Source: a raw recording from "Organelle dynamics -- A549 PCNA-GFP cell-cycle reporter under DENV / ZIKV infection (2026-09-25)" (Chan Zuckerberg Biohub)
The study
Live A549 human lung adenocarcinoma cells, endogenously tagged with PCNA-GFP and seeded at 70,000 per well, were left uninfected (well C2) or infected with Dengue (C3) or Zika virus (C4), each at MOI 5, and imaged in 3D on the mantis label-free and light-sheet microscope. There are 33 fields per condition.

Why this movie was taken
It is one field of the Zika condition in a systematic collection recording a cell-cycle reporter with and without infection. It was not chosen for what it shows and may be uneventful. Left: PCNA fluorescence (white), a reporter of S-phase DNA replication foci. Right: label-free phase of the same field, one plane. There are 91 frames, 30 min apart, from 3 h to 48 h after infection; 0.227 µm per pixel. The fluorescence is a projection that may not span the cells' whole depth, shown at fixed contrast with gamma 0.55; the brightest parts can saturate. Bleaching, drift and focus are uncorrected. No channel reports which cells are infected. Fields of one well can overlap, so they are not independent replicates.

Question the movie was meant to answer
How do the PCNA signal, its pattern within cells, and the shape, number and behaviour of the cells change, if at all, between 3 and 48 h after addition of Zika virus?

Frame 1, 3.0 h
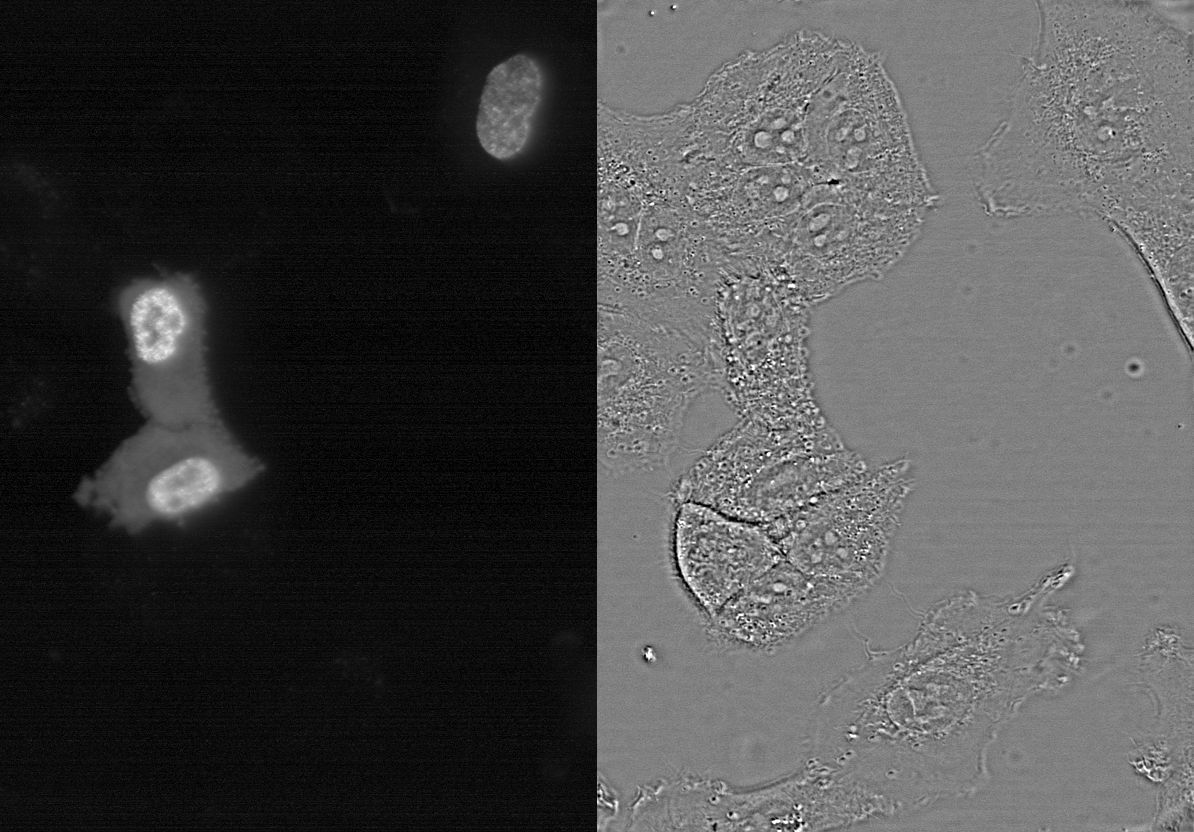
A549 cells are flat, motile lung epithelial cells that gather into islands, and here they carry PCNA-GFP. PCNA is the ring-shaped clamp that holds DNA polymerase on its template. It is diffuse in the nucleus in G1 and G2, and in S phase it collects at replication sites, starting as many fine foci and ending as fewer, larger ones. Zika is an RNA virus that replicates on ER membranes in the cytoplasm and does not need host DNA synthesis. In other cell types it can disturb the cell cycle, swell the ER into vacuoles and kill cells. The movie asks whether any of this appears here, without showing which cells are infected.

At 3 h, early after virus addition, the cells look healthy: most are well spread, with clear nucleoli, granular cytoplasm and thin, ruffled margins facing open substrate. One lower-island cell is drawn in and sharply bordered with no visible nucleoli, so it is probably in mitosis. Only three nuclei show obvious PCNA-GFP, so most cells probably express little or no tag. Two touching cells are bright, with some PCNA in the cytoplasm. Dense PCNA clusters surround dark gaps, probably nucleoli, most sharply in the upper nucleus, which suggests active S phase; the lower is smoother but probably also replicating. Their matched brightness hints that they are sisters. The third, distant nucleus is dimmer and finely mottled, so its phase is uncertain.

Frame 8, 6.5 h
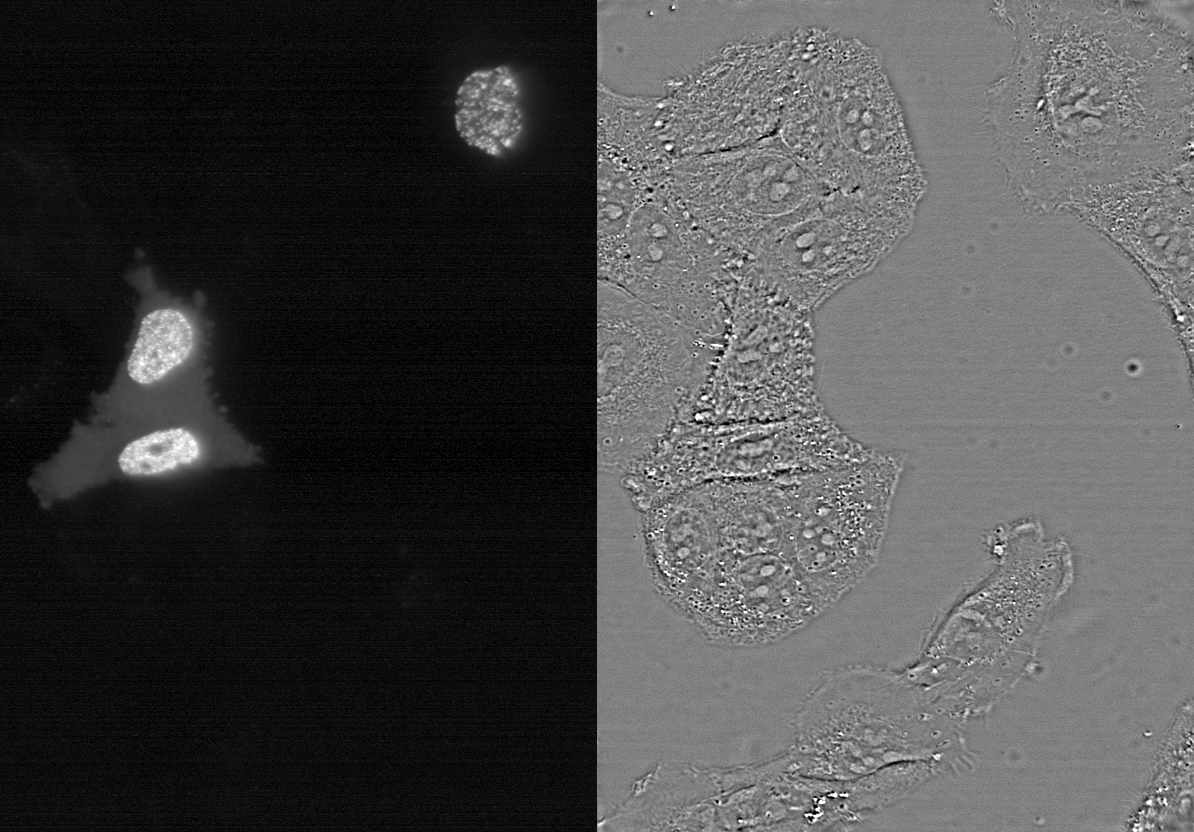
The cell cycle keeps running during the first hours after Zika addition. The distant nucleus, whose phase was uncertain, is now clearly replicating: its mottled PCNA sharpens into discrete foci from about 5.5 h and strong puncta by 6.5 h, as the clamp concentrates on DNA at active forks. Whether it has just entered S phase or is moving to a later pattern is unclear, since the puncta are rather coarse.

The bright pair stays in S phase and broadly in step, which fits sisters. PCNA clusters around wide gaps become a finer, more even texture, probably as replication shifts to other chromatin domains, though the lower nucleus's sudden sharpening at 3.5 h may be focus.

Untagged cells divide as well. The contracted lower-island cell has become two nucleated cells by 4.0-4.5 h. The large isolated cell loses its nuclear outline at 4.0 h and at 4.5 h is two contracted bodies joined by a narrow bridge on retraction fibres, so it is caught in cytokinesis; the daughters respread by 5.5 h. An upper-island cell contracts at 6.0 h with condensed, bar-like structures, probably chromosomes, in place of its nucleoli and flattens by 6.5 h, so it is probably dividing rather than merely contracting. No vacuolation or death is evident.

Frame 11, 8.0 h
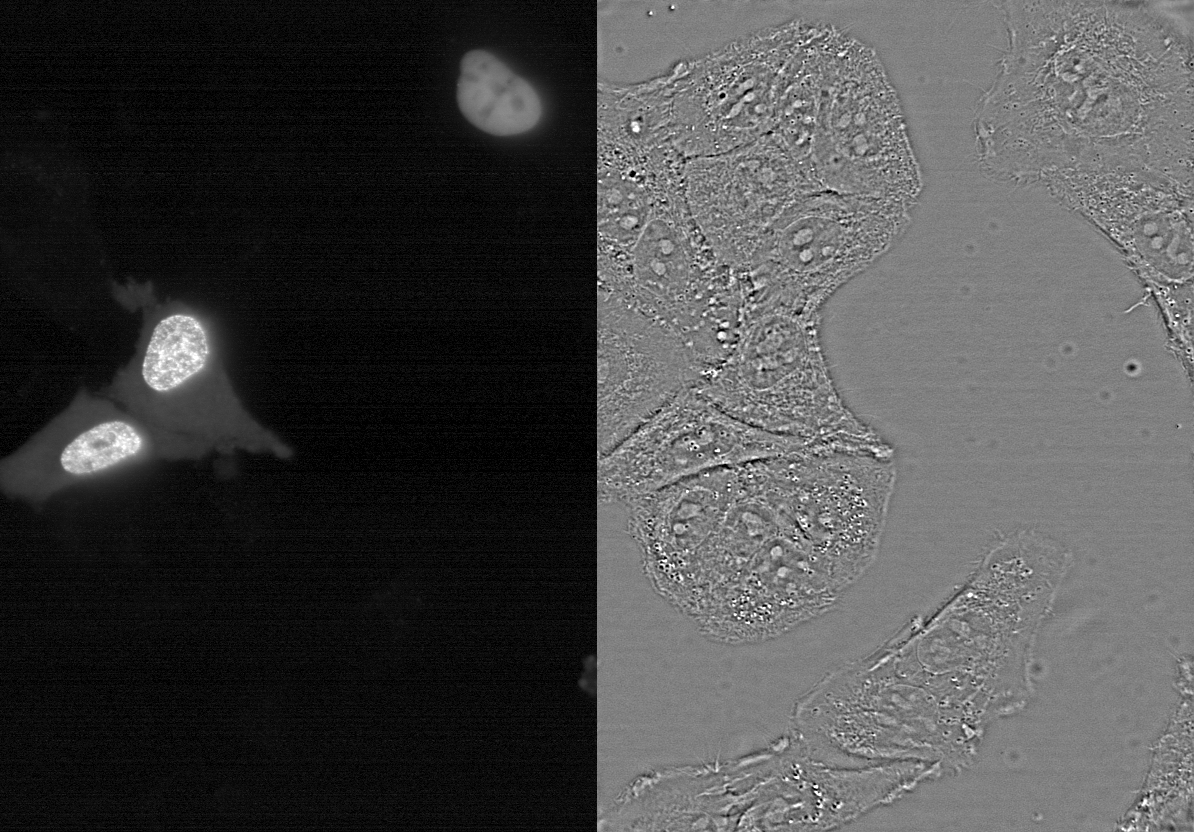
The distant cell finishes DNA replication between 7.0 and 7.5 h. Its PCNA first gathers into fewer, larger, brighter foci, the usual late-S pattern, then spreads evenly through the nucleus, leaving only the nucleoli dark. This is expected when the last forks finish and clamps are unloaded from DNA. The smooth state persists at 8 h while the neighbouring pair keeps sharp foci, so focus loss is unlikely and the cell is probably in G2. This settles the earlier doubt: its coarse puncta marked late S phase, not entry.

The bright pair is still replicating, with dense foci now forming a slightly coarser network, perhaps a move toward later-replicating chromatin. The lower cell migrates away from its partner, and a clear border opens between their PCNA-containing cytoplasms. The two isolated cells, probably the recent daughters, respread and broaden their contact. No vacuolation or death is evident, and completed S phase shows no arrest in this one cell, whose infection status is unknown.

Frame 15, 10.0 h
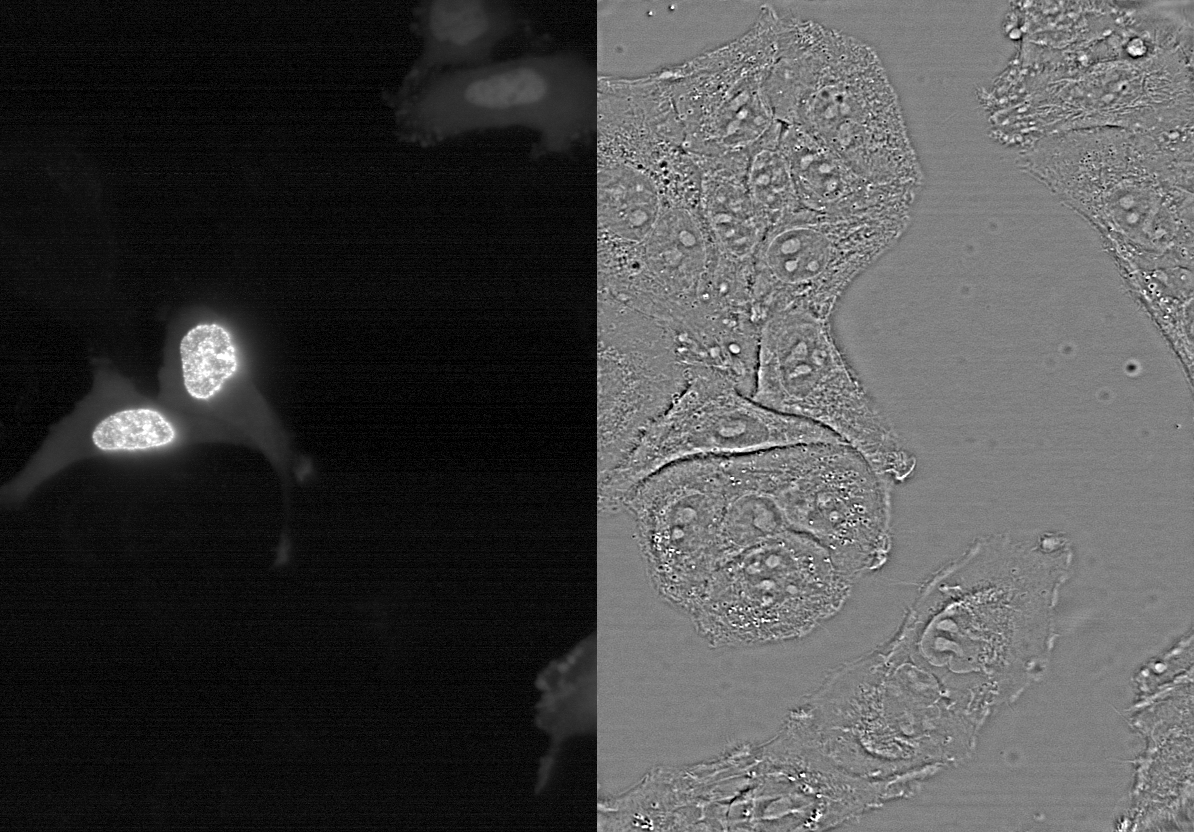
The distant PCNA-GFP cell completes its cycle, confirming that its smooth nucleus marked G2. Between 8.5 and 9.0 h its nuclear envelope breaks down, so PCNA spreads through the whole cell and the nucleoli vanish. By 9.5 h it has become two rounded bodies held by retraction fibres. By 10 h the daughters are flattening and PCNA is re-entering their nuclei, still dim because the pool was divided and import is probably incomplete. G2 lasted only about 1-2 h, so this cell, infected or not, shows no G2/M block.

An untagged island cell probably divides too: it becomes sharply bordered with obscured nucleoli at 8.5 h, and two smaller nuclei occupy its place by 9.5-10 h.

The bright pair has now been replicating for at least 7 h. PCNA foci increasingly line the nuclear edge, as expected in mid-S when peripheral heterochromatin replicates. The nuclei draw closer again, while the upper cell withdraws one process and extends a thin one along the neighbouring cells. No vacuolation or death is evident.

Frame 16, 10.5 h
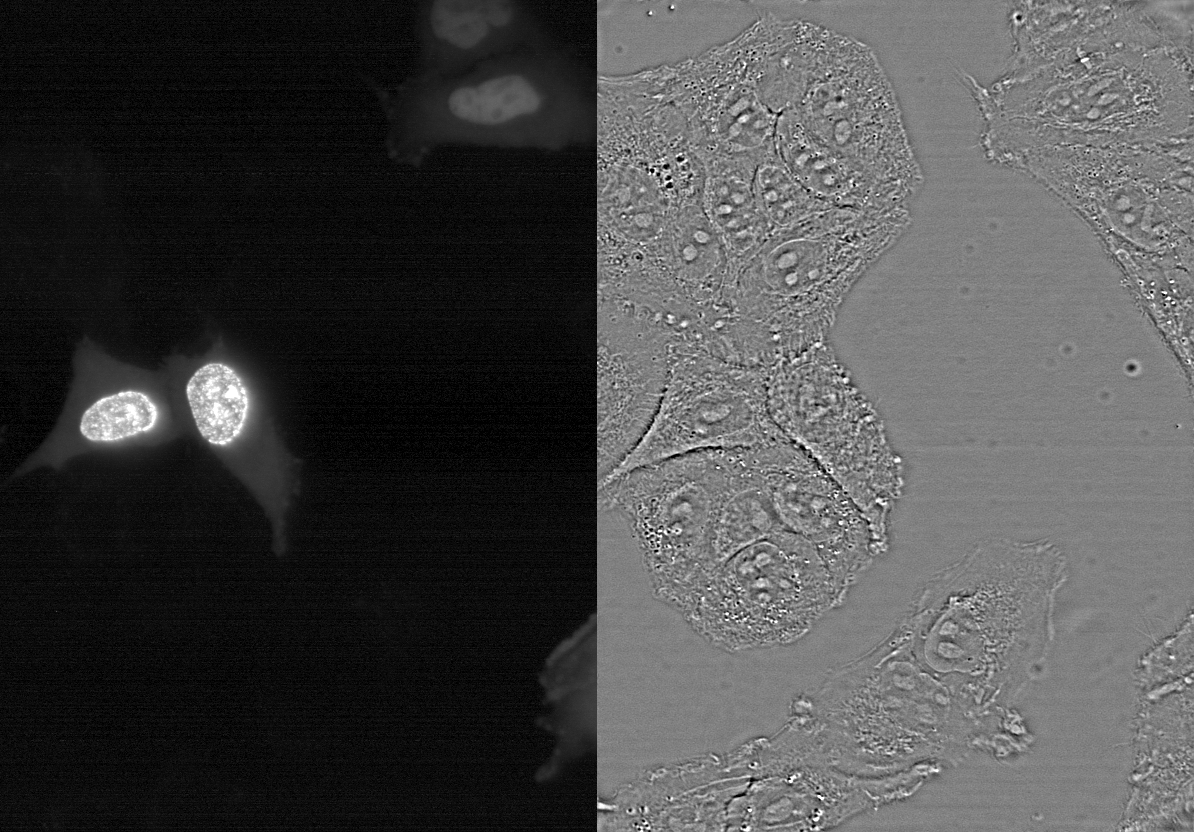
The new PCNA-GFP daughters are rebuilding interphase nuclei and entering G1. Their nuclei have enlarged, PCNA stands out more from the cytoplasm, and dark nucleolar gaps have returned, so nuclear import and nucleolar reassembly are well under way about an hour after division. PCNA is smooth, with no replication foci, as expected before the next S phase. Both cells have also spread out.

The bright pair remains in mid-to-late S phase. Foci still line the nuclear edge, and the upper nucleus has larger internal clusters, probably heterochromatin around nucleoli.

The two cells also rearrange. The lower cell withdraws the tapering arm it had wedged beneath its partner, and the upper cell slides into that space, directly bordering the four-cell group with one broad tail. That tail ends almost where its thin process ended half an hour before, so the cell has probably thickened an existing attachment and pulled its body along it. This looks like ordinary motility, with no clear damage.

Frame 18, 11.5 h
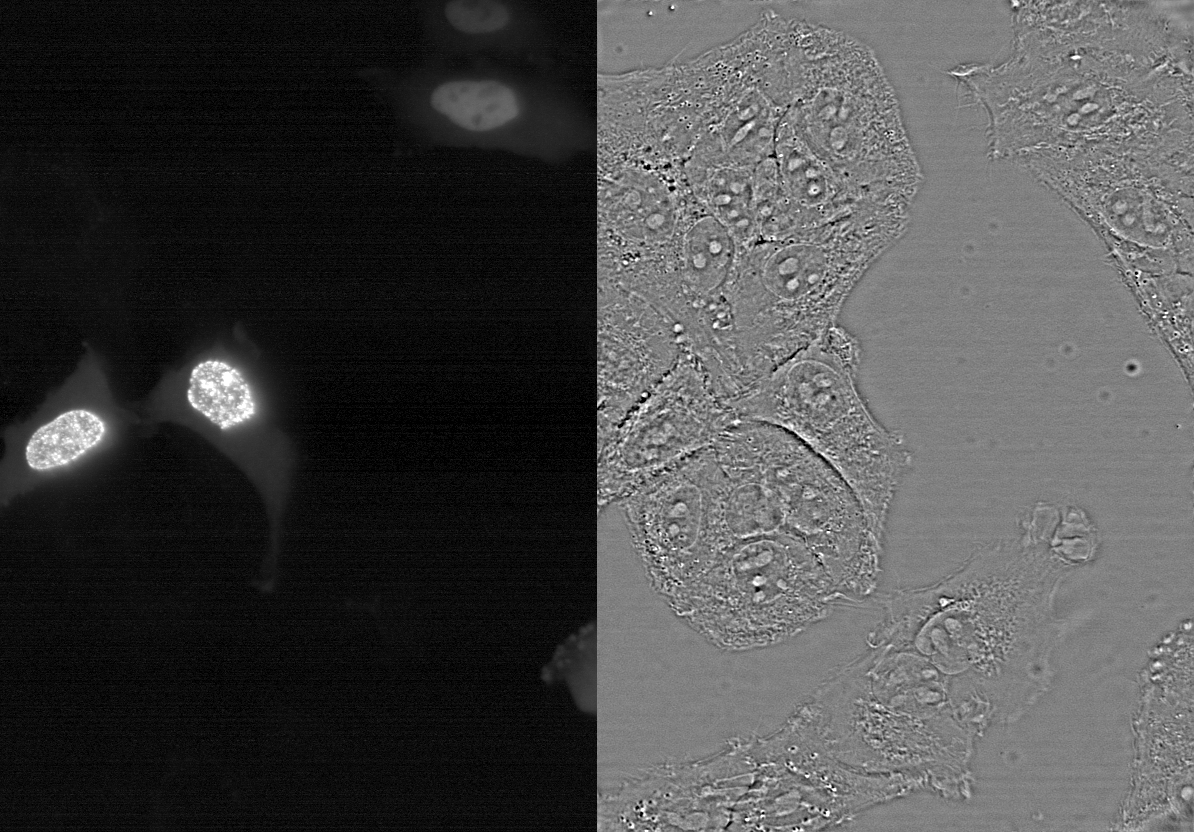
The bright pair is still copying DNA, now for at least 8.5 h, and both cells are probably nearing late S phase. PCNA remains in discrete foci at the nuclear edge and inside, with the largest clusters in the upper nucleus. No foci have dispersed, so neither cell has reached G2. The lower cell moves away, leaving only thin processes between the two, while the upper cell's tail narrows along the four-cell group.

The new daughters continue into G1: their PCNA stays smooth around clear nucleolar gaps and stands out more from the cytoplasm, consistent with continued nuclear import.

A flat untagged cell beside the pair pulls into a round body with radial retraction fibres at 11.0 h, but spread cytoplasm fills the space again by 11.5 h. Mitotic rounding is possible, but without visible daughters a brief contraction is equally plausible. The dim PCNA-positive cell at the field edge withdraws its lamella and forms small surface protrusions; its nucleus is out of view, so the cause is unclear. I see no vacuolation or clear death.

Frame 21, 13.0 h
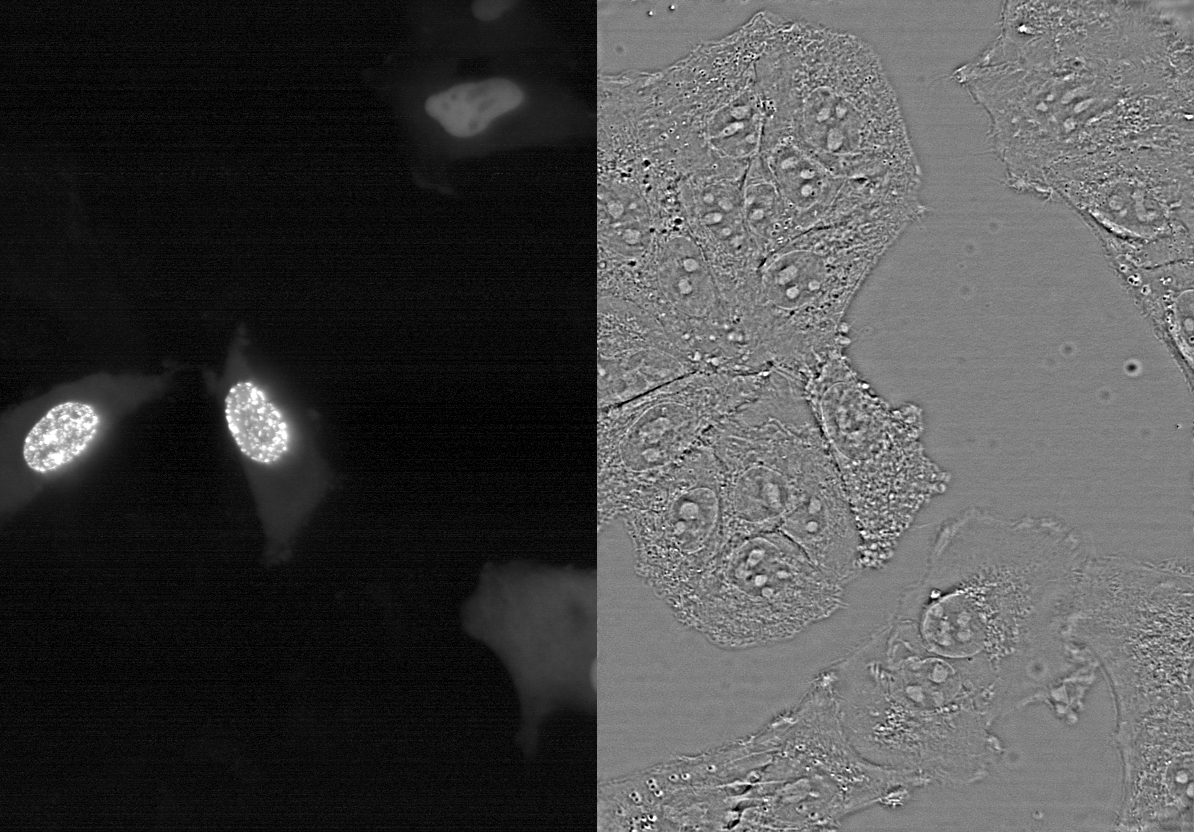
The bright pair is still replicating DNA, now for at least 10 h, and is probably in late S phase. In the upper nucleus, PCNA resolves from dense foci and large internal clusters into fewer, well-separated spots, many at the nuclear edge, as expected when mainly late-replicating heterochromatin remains. The lower nucleus keeps coarse clusters. Neither has become smooth, so G2 has not begun.

Meanwhile the upper cell contracts. It pushes a stalked protrusion onto open substrate at 12.0 h, then withdraws most of it and shortens its tail. By 12.5-13.0 h its surface is covered in small rounded bumps, probably blebs from actomyosin contraction. Its intact, replicating nucleus argues against death so far, but a stress response cannot be excluded.

The dim field-edge cell advances a broad lamella to the isolated pair, so its earlier withdrawal was reversible. Only its PCNA-containing cytoplasm is in view; the interphase nucleus appearing nearby shows no PCNA signal and probably belongs to an untagged neighbour, so this cell's phase is still unknown. The G1 daughter still fully in view keeps smooth PCNA while its nucleus becomes indented. No vacuolation is evident.

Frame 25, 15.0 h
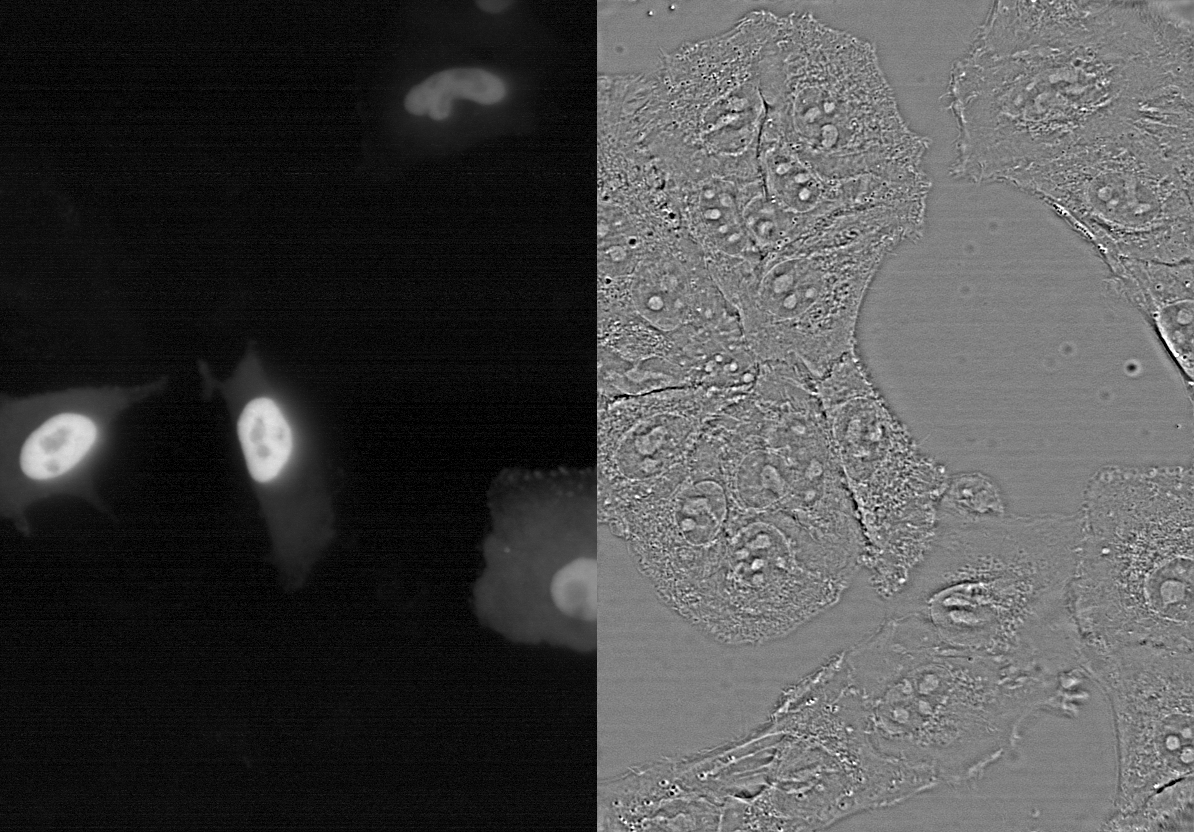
The bright pair finishes replicating DNA and enters G2. In the upper nucleus, late-S PCNA spots are still prominent at 13.5 h, but by 14.0 h PCNA is nearly uniform around the nucleoli, with only a few remnants that disappear by 15.0 h. The lower nucleus still has large clusters at 14.0 h, then becomes smooth by 14.5 h. This sharp change fits the last forks finishing and clamps being unloaded, freeing PCNA into the nucleoplasm. Their near-synchrony after at least 10.5-11 h of visible S phase strengthens the sister interpretation. Neither cell stalls in S phase, though infection status is unknown.

The upper cell's blebs subside by 14.0 h and its tail respreads, so the earlier contraction was reversible and death is less likely. The field-edge cell converts small ruffles into a broad lamella; its smooth PCNA shows it is outside S phase. The G1 daughter also remains smooth as its nucleus bends further, probably under cytoskeletal force. No vacuolation or death is evident.

